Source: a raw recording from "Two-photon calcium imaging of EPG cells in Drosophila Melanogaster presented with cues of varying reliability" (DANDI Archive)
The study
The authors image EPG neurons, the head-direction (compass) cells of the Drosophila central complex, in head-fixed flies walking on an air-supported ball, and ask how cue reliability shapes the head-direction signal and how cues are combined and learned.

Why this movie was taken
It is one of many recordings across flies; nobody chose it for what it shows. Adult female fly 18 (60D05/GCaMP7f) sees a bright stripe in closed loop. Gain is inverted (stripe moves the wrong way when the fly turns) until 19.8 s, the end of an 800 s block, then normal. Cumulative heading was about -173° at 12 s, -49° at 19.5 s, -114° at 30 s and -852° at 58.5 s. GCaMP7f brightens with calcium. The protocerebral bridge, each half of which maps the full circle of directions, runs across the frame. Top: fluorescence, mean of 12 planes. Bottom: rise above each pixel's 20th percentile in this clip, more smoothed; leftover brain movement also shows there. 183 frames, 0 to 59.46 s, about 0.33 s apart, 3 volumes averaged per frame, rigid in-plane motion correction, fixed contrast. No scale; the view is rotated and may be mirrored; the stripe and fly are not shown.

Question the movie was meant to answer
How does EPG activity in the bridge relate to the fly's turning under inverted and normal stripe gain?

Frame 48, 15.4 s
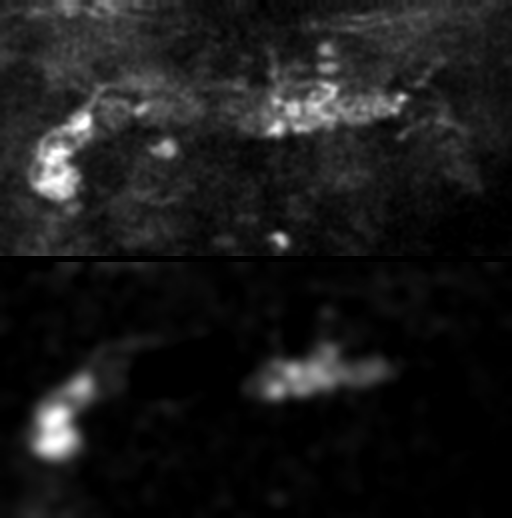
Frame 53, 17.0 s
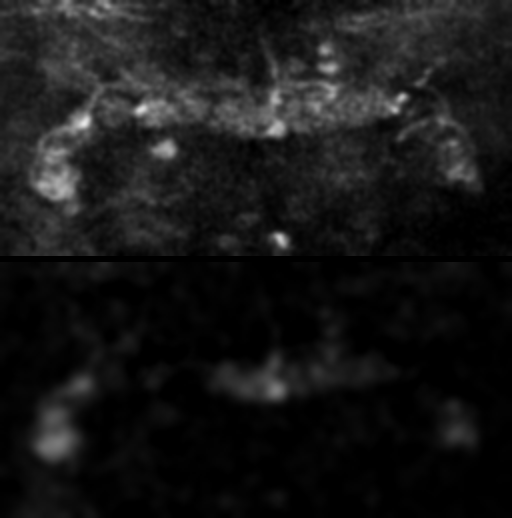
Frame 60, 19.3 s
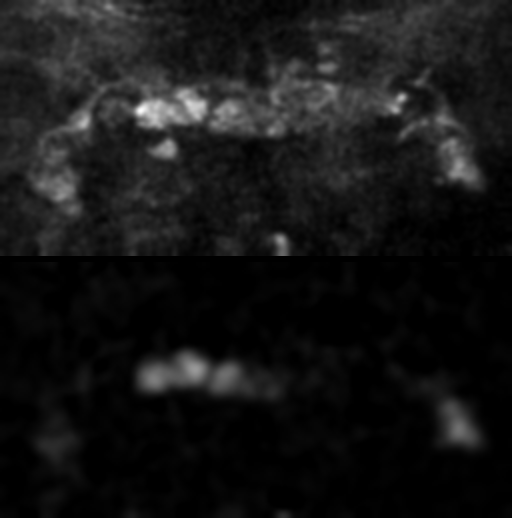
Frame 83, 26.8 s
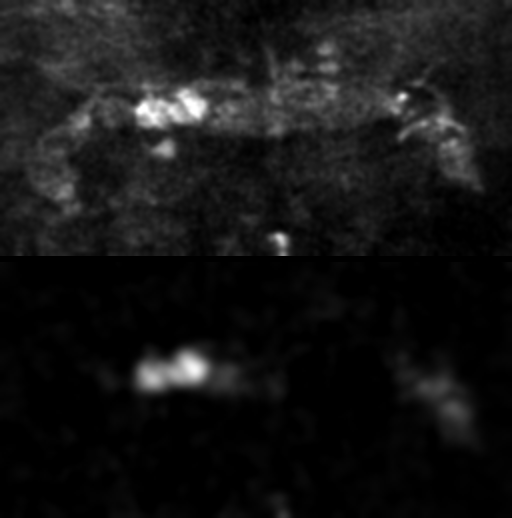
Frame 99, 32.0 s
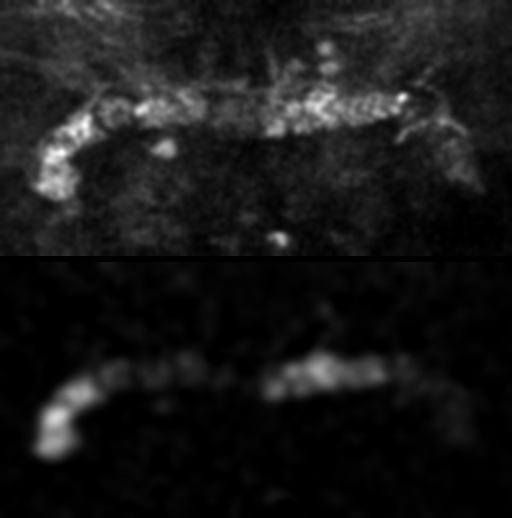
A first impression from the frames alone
A transient loss of tracking after the switch that could be the aftereffect of a learned inverted visual map. Seen with the headings: from 21 to 24 s the fly turns about 67° negative but the bump barely advances. By 26.8 s it has slipped back by about a glomerulus, although the fly turned back only about 12°. After 30 s bump and heading displacements roughly agree. Inference: if ring-neuron synapses had learned a mirror-reversed stripe map, that map would agree with self-motion under inversion and oppose it just after the switch, until it was relearned. This predicts a brief period of low effective gain, which is what appears here. Drift towards a favoured position is the main rival.

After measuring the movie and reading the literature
Fly compass slips after visual rules flip back
In one fly, the brain's compass signal lagged behind the fly's turning and then slid backwards in the first ten seconds after a backwards-moving stripe was returned to normal, but similar slips happen at other times and in other flies, so the clip cannot show that a learned reversal caused it.

This is one event in one fly. Two tests that would decide its cause, alignment to the stripe's actual position and repetition in other flies that learned the inversion, cannot be run on these clips.

The compass bump appears in both halves of the bridge and should move with each turn. Four trackers agree on what it did. From 19.5 to 24 s the fly turned 65° and the bump advanced only 12-21°. From 24 to 27 s it slid back 51-94°, one to two glomeruli, while the fly turned back 12°. Individual glomeruli show the shift and tissue landmarks hardly moved. Averaging planes and volumes could not create it; the 1.5 s heading samples do limit how well lag can be judged. Tracking was not simply lost: at lags of 0-0.5 s the bump's steps still followed the turns in the correct direction (r about -0.75), with a slow backward drift added, although this vanished at 1 s lag.

The aftereffect idea has some support. In the last 20 s of inversion this bump followed heading rather than the stripe (0.93 versus 0.28), as the paper describes for flies that learn a mirrored map. Over the 11 s after the switch the bump aligned better with the reversed direction (0.91 versus 0.65). None of 3 other inverted-to-normal movies did this, but only fly 19 is a useful contrast.

Against it, there was no reversal in the first 6 s (0.90 versus 0.89), and 17-22% of 113 unrelated heading traces match the 11 s effect. Slips of at least 50° with little turning occur in 3-9 of about 35 normal-gain windows of the five other movies, depending on lag. A mirrored map, a normal map with a free offset and a fixed position fit equally. Recovery after 30 s is only partial: tracking is fair at 33-45 s and poor at 45-58.5 s.

My first favoured cause, a pull to one preferred position, also failed: fitted outside the window it was not significant and predicted the wrong direction at two of three lags. I therefore infer only a non-specific slip of a loosely anchored bump (0.5). A mirrored-map aftereffect gets 0.22 and recapture by a normal or older map 0.18. One measurement favours a change at the switch: at 1-1.5 s lag the mismatch slightly exceeds every earlier window, though not at shorter lags.

The nearest paper opened is the source, which reports learning within inversion; in the passages read it does not report the return to normal gain. What remains new is a hypothesis for the paper's 14 flies, not a result.

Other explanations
1. Aftereffect of a learned mirrored map (about 0.22). FOR: this fly's bump followed true heading rather than the stripe under inversion (R 0.93 vs 0.28); over 19.8-31 s alignment reversed (R(+1)=0.91, R(-1)=0.65); by 30 s the bump sat 50-55° from its switch position in the reversed direction, near the predicted 65°. AGAINST: no reversal in the first 6 s, when it should be strongest (0.90 vs 0.89); step-wise movement stayed in the correct direction (r=-0.78; mirror-only step error 45° vs 24° for correct tracking at lag 0; nearly equal at 1 s, 30 vs 34°); surrogates 17-22%; 1 fly. A mirrored pull weaker than self-motion could still give slow drift. Following heading can also mean ignoring the stripe.
2. A normal or older stripe map recaptures the bump (about 0.18). With free offset it fits as well (7.2° vs 7.3° mirrored vs 7.5° fixed position). Needs stripe position.
3. Pull to one favoured position (about 0.06). FOR: rests at -82, -102, -97, -71° at four times, chosen by eye, and within 30° of -90° in 33% of samples outside the window (17% if uniform). AGAINST: out-of-window test failed.
4. Lag or sparse heading samples as whole cause (about 0.03): could explain part of the stall, not the slip.
5. Motion or display artefact (about 0.01): checks.

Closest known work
Nearest, opened: PMC12321575, the source paper. Same: flies, protocol and learned inversion, with modelled weight reversal. Left as new: only the suggestion of a brief aftereffect on return to normal gain, which this clip does not establish.
PMC11065082 (opened, passages): describes rodent place-cell gain recalibration that shows after landmarks are extinguished. Same: a lasting effect of prolonged cue conflict. Differs: path-integration gain, not a mirrored visual map; rodents.
PMC10060160 (not opened; abstract): head-direction drift without anchoring, and reorientation, in mammals; same general kind as my best explanation.
PMC9729112 (not opened; abstract): dopamine promotes fly head-direction plasticity during turning; background only.
Reference 22 of the source paper (optogenetically created inversion) is known to me only through the source paper; not found by search.

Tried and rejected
Motion, saturation or duplicated frames as cause: rejected. Pure lag: cannot give the backward slip. Favoured-position drift, my earlier preferred cause: failed out of window. Three-model comparison over 19.8-31 s: ties, not discriminating; longer-window fits were cut off and are not used. Surrogate headings across trackers, lags and windows: one-sided fractions 0.17-0.22 for 19.8-31 s, 0.24-0.33 for 21-30 s, 0.26-0.80 for 19.8-26 s. Positive control: the alignment measure finds the expected sign flip in both flies entering inversion over 19.8-31 s (R(+1)=0.98 vs 0.69, 0.95 vs 0.25; lag 0.5 s). Step slopes over whole blocks are aliased at fast turns. Not possible here: alignment to stripe position, and a learner/non-learner comparison. Literature searches returned no fly inverted-gain aftereffect.

